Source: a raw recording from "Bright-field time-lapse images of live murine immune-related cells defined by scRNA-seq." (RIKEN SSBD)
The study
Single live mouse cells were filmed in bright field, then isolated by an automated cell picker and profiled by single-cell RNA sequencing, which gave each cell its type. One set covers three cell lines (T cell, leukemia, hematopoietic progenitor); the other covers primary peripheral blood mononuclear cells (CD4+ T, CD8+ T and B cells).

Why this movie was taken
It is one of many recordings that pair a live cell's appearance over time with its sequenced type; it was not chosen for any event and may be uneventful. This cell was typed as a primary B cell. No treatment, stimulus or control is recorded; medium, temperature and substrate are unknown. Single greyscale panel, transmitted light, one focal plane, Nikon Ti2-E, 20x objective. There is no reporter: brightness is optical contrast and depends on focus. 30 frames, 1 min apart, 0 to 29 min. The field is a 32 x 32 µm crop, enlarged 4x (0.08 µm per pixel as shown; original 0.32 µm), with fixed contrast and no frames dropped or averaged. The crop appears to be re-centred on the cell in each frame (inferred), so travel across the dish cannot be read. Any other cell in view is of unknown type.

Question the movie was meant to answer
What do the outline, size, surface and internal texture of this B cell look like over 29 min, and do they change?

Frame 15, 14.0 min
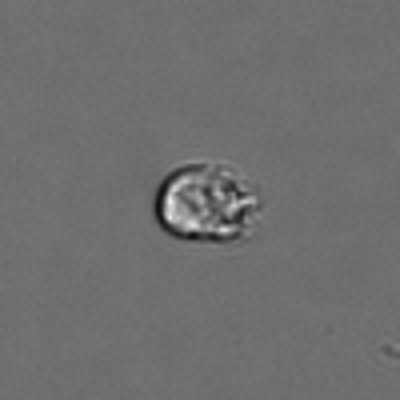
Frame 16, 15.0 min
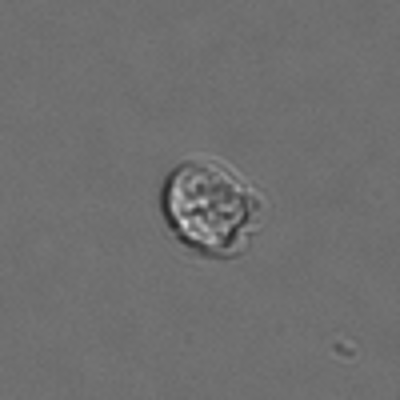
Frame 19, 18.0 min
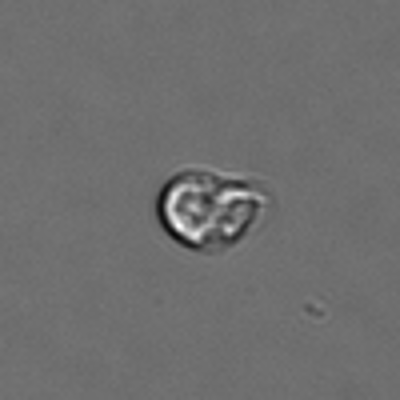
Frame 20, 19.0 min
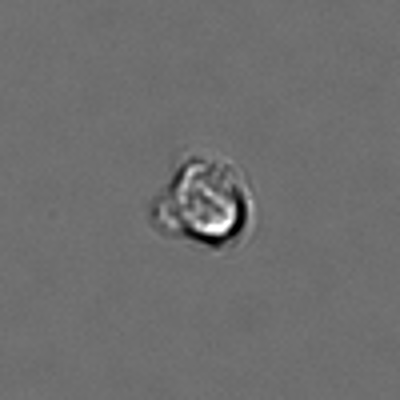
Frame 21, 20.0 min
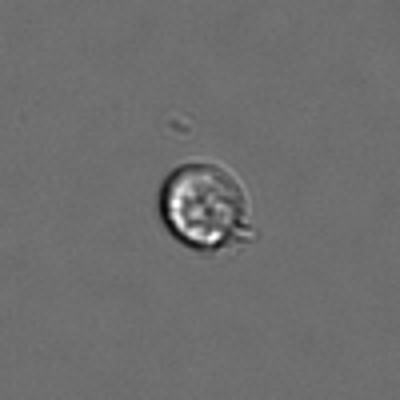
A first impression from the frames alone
Travel has a slow phase and fast phases; in the slow phase the steps turn with the protrusion. Seen (estimates from the contact sheets, about ±1 µm): relative to the particle, the cell shifts about 4, 1, 2.5 and 2 µm per minute from 14 to 18 min, then about 11, 8, 5, 10 and 7 µm per minute from 18 to 23 min. Between 24 and 28 min the steps are about 10, 3, 8 and 5.5 µm. The slow run covers the most elaborate shapes (ragged end, paired lobes, fan with rod, pointed tip). Its heading also changes: toward the ragged, lobed end, then toward the fan, then toward the pointed tip. The isolated slow step at 25-26 min ends with a thread and veil. Fast steps keep a narrow heading and include round shapes at 20, 25 and 27 min. Inference: the cell may alternate between a weakly attached, mostly carried state and a briefly attached state in which protrusions brake or steer it. The notes treat travel as one undecided process; splitting it by speed could resolve crawling from drift. The match is imperfect, since the 20-22 min steps are fast with a process present, and centring errors matter for the smallest steps.

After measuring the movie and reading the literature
Most of this cell's travel is probably passive drift
This immune cell really does slow down for about four minutes and then speed up, but four of five other filmed cells, two of them round, travel in the same direction, so most of its travel is probably passive carrying, and braking or steering by its protrusions is not shown.

The decisive tests, round neighbours in the uncropped field and imaging of contact, could not be run. The cause of the carry and any attachment are untested.

The crop re-centres on the cell and hides its travel, but a fixed background remains. Registering it recovers 29 of 29 steps. Specks stay still in that frame, a shard in another movie does so to under 0.2 µm, and a non-drifting T cell gives almost no net travel. The steps are therefore real motion over the dish, not a product of cropping or stage drift.

The first reader's speeds hold. From 14 to 18 min the cell moves 4.3, 0.9, 1.6 and 2.2 µm per minute, then 10.4, 8.4, 5.1, 10.1 and 7.0. The pattern survives two other centrings, and the slow run turns.

Most net travel is probably passive. Four of five other cells, on plates 5, 7 and 8, drift at 70 to 78 degrees; this plate 6 cell drifts at 69. Two are round B cells without evident protrusions, with steps of 3.9 to 11.9 and 1.3 to 13.3 µm per minute. Speed can change without protrusions in 2 of 2. An earlier claim that one slowed beside debris was a centring error and is withdrawn.

The slow run is not explained by those controls. Neither round cell shows a sustained slow run (0 of 2), and the run is rarer than constant drift plus noise predicts (p 0.001 to 0.014; permutation 0.022 to 0.035; post hoc). Chance fluctuation and brief sticking remain about equally likely.

Braking by protrusions is not supported. The largest veil goes with ordinary fast steps, and speed does not fall with protrusion size here; in the other protrusive B cell it weakly rises. Steering is weak: heading follows the protrusion in the four slow steps (cosine 0.79 to 0.94), but also through neighbouring faster steps, and in 0 of 2 other protrusive drifting cells. Drift-subtracted motion leans slightly away from protrusions at frame end.

The two protrusive B cells wander sideways about twice as much as the two round ones (2.6 to 3.0 against 1.2 to 1.4 µm per minute, p 0.003 to 0.07). That hints at motion of their own, from two cells each.

No source paper was found beyond the record. The nearest opened paper shows unattached Dictyostelium extending pseudopods and swimming slowly. What is left is one carried B cell with one slow run of unknown cause.

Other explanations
1. Fluctuating carry with no sticking, as the cause of the slow run: about 45%. For: round cells vary too; Brownian motion of a 7 µm sphere is estimated at 1.5-2.7 µm per minute per axis (Stokes-Einstein). Against: constant drift plus such noise gives so slow a run with p 0.001-0.014, and 0 of 2 round cells shows one.

2. Brief sticking without protrusion steering: about 40%. For: those numbers, and 0.9-2.2 µm/min overlaps the non-drifting T cell (0.2-2.9). Against: contact not imaged; the run was picked post hoc.

3. Protrusions brake or steer (first reader): about 12%. For: in the four slow steps heading follows protrusion direction, cosine 0.79-0.94, p 0.004-0.054. Against: one run, n = 4. High alignment also spans frames 11-19, including steps of 5.3 and 9.6 µm/min. Across the slowest third only 1 of 4 tests reaches p below 0.05 (and 1 of 4 in the fastest third). 0 of 2 other protrusive drifting cells shows slow-step alignment. Speed does not fall with protrusion area here; in the other protrusive B cell it weakly rises, rho 0.33-0.48. Late protrusions mostly point down-drift, so chance agreement is high.

4. Stage drift, below 3%: specks and shard stay fixed to the background while cells pass.

5. Centring error, below 5% for the speed pattern, which survives three centrings; it can bias headings of the smallest steps.

Net travel and slow-run cause are separate questions; 1-3 concern the slow run.

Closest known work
Nearest opened: PMC3212573 (passages), Van Haastert 2011, Dictyostelium. Same: cells keep extending pseudopods when unattached; adhesion separates walking, gliding and swimming; swimming about 3 µm/min toward extended pseudopods. Differs: other organism, no passive carry. Left as new: only that a blood B cell in this dataset keeps extending protrusions while being carried, with one slow run of unknown cause.

PMC10651737 (passages), review of upstream migration: leukocytes attached at one end and passively steered by the other under flow; includes marginal zone B cells. Differs: defined shear and ICAM-1/VCAM-1.

PMC9627044 (passages): mouse B cells move about 7.9 µm/min in follicles. Same speed scale; differs in tissue and chemokine drive.

PMC11355451 (passages): stage drift and jitter correction. Differs: that error is excluded here.

PMC12994749 (abstract in search only): model in which adhesion-free bleb migration is inefficient.

No opened paper reports this drift of lymphocytes.

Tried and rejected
- Withdrawn: slowing of the plate7_56 round cell at a shard, and its 16.9 µm/min step; centring errors. A check, 17 and 20 values for that movie beyond frame 17 are not used; the shard-registration check does not depend on them.
- Speed versus protrusion area: no relation in the main movie. The first segmentation included halo, hence the ring measure.
- Drift-subtracted residual versus protrusion: null at frame start, slightly negative at frame end (p 0.046, one of several). In the CD4+ T cell it was negative too (p 0.003), against steering toward protrusions.
- Eye-marked directions: slow-run frame ends aligned (0.95, p 0.004-0.042), not blinded; frame starts not (p 0.10-0.41).
- Alignment in other movies: no slow-step support except 1 of 4 tests in the non-drifting T cell (p 0.037). Some four-step windows elsewhere also reach high alignment by scanning (0.95 in the CD4+ T cell).
- Synchrony of speeds across movies: not reliable.
- High-gain views saturated, unused.

